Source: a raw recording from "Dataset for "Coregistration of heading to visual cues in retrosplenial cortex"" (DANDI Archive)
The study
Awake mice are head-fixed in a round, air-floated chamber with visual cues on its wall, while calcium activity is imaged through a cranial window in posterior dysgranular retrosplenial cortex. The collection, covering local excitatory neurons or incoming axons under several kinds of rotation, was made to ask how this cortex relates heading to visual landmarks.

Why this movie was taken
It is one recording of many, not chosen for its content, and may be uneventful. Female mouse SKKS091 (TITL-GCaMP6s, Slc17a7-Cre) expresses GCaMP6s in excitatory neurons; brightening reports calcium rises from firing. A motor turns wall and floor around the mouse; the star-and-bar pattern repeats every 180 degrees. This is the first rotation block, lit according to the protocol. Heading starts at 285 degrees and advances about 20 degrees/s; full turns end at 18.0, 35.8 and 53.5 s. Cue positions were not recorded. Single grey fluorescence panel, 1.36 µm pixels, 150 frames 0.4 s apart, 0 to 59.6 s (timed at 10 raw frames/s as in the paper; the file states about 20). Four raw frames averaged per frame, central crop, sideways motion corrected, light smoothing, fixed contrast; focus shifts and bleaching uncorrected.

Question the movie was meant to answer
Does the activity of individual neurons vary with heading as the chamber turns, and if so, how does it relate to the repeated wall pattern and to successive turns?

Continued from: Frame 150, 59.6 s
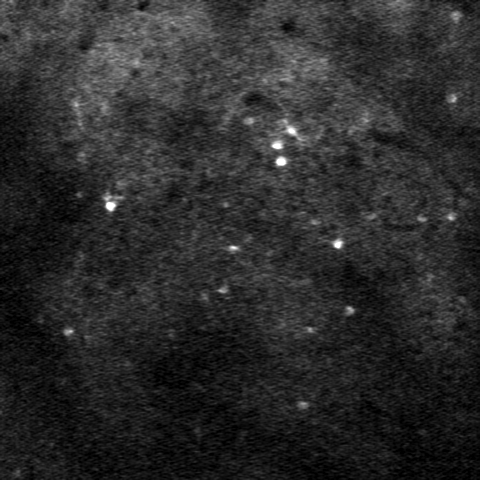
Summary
Excitatory neurons of retrosplenial cortex fire in bursts, and GCaMP6s turns the resulting calcium entry into brightening that lasts a second or more. Few cells are active at once, and the set keeps changing. At 0 s a group of three, part of a cluster and an isolated cell are bright. From 6 s firing shifts to a cell below the vessel, then to a lower and a process-bearing neighbour. These three fade by 14.4 s but fire again repeatedly. A fourth neuron beside them, silent for the first two turns, joins from 41 s and then stays bright almost throughout. The process-bearing neighbour fires again at 58.8 to 59.6 s.

Two cells need keeping apart. The isolated cell bright at 0 s is not the one that brightens after 17 s; it fires again at 8, 25.6 and 35.6 s. The fourth neuron is not the process-bearing neighbour. Brief dips shared by many cells, such as that at 47 s, suggest that depth shifts add to the faint changes.

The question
The movie answers partly. Most bright cells change during rotation without following heading, but a few recur. The clearest is a very small spot that peaks at about 10, 28 and 46 s, near 130 degrees on each of three turns, and hardly lights otherwise, as single-heading firing would give. A faint cell nearer the centre does much the same, more weakly. The process-bearing neighbour fires near 1.6, 12, 21 to 24, 29 to 32, 39 and 46 s, roughly every half turn, as a repeated view could produce, but its timing wanders and it skips the slot near 50 s. The opening isolated cell fires near 285 and 85 degrees, nearly opposite headings, though not on every turn. The cell below the vessel often recovers near 45 to 60 degrees, but its peaks wander and it is dim at 48 degrees at the end.

Across the 80 brightest spots, 24 matched between half turns better than 95% of shuffles, where about 4 would by chance. Two of three other recordings with the repeating wall gave 13 and 15, the third none; two recordings not listed with it gave 3 each. This fits some influence of the repeated pattern. In rats, many retrosplenial neurons take on the symmetry of their surroundings, mostly in the dysgranular part [PMC9761682]. It is not proof: spots share movement and inputs, cue positions are unknown, and focus is uncorrected.

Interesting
1. A tiny spot lights at the same heading on three turns. It may be a dendrite or the edge of a heading-selective soma. Confidence is moderate that the recurrence is real, low as to cause, because depth movement locked to rotation could bring it into view. Test over many turns, in both directions and in darkness, with a calcium-independent reference label.

2. Somas and attached processes brighten together, in the cell below the vessel at 36.8 s and its process-bearing neighbour at 59.6 s. Strong bursts probably carry calcium signals into dendrites. I am fairly sure of the joint brightening, less of its cause, since depth shift could reveal a process. Test with fast volumetric imaging and the same reference label.

3. Two of the opening three cells are almost gone by 59.6 s, while neurons silent for two turns or more become prominent from 41 and 48 s. This could be slow turnover of the active population or adaptation to rotation. Confidence is low, because tilt or drift could do the same; the background does not darken, so bleaching alone is unlikely. Test with before-and-after depth stacks, then compare later blocks.

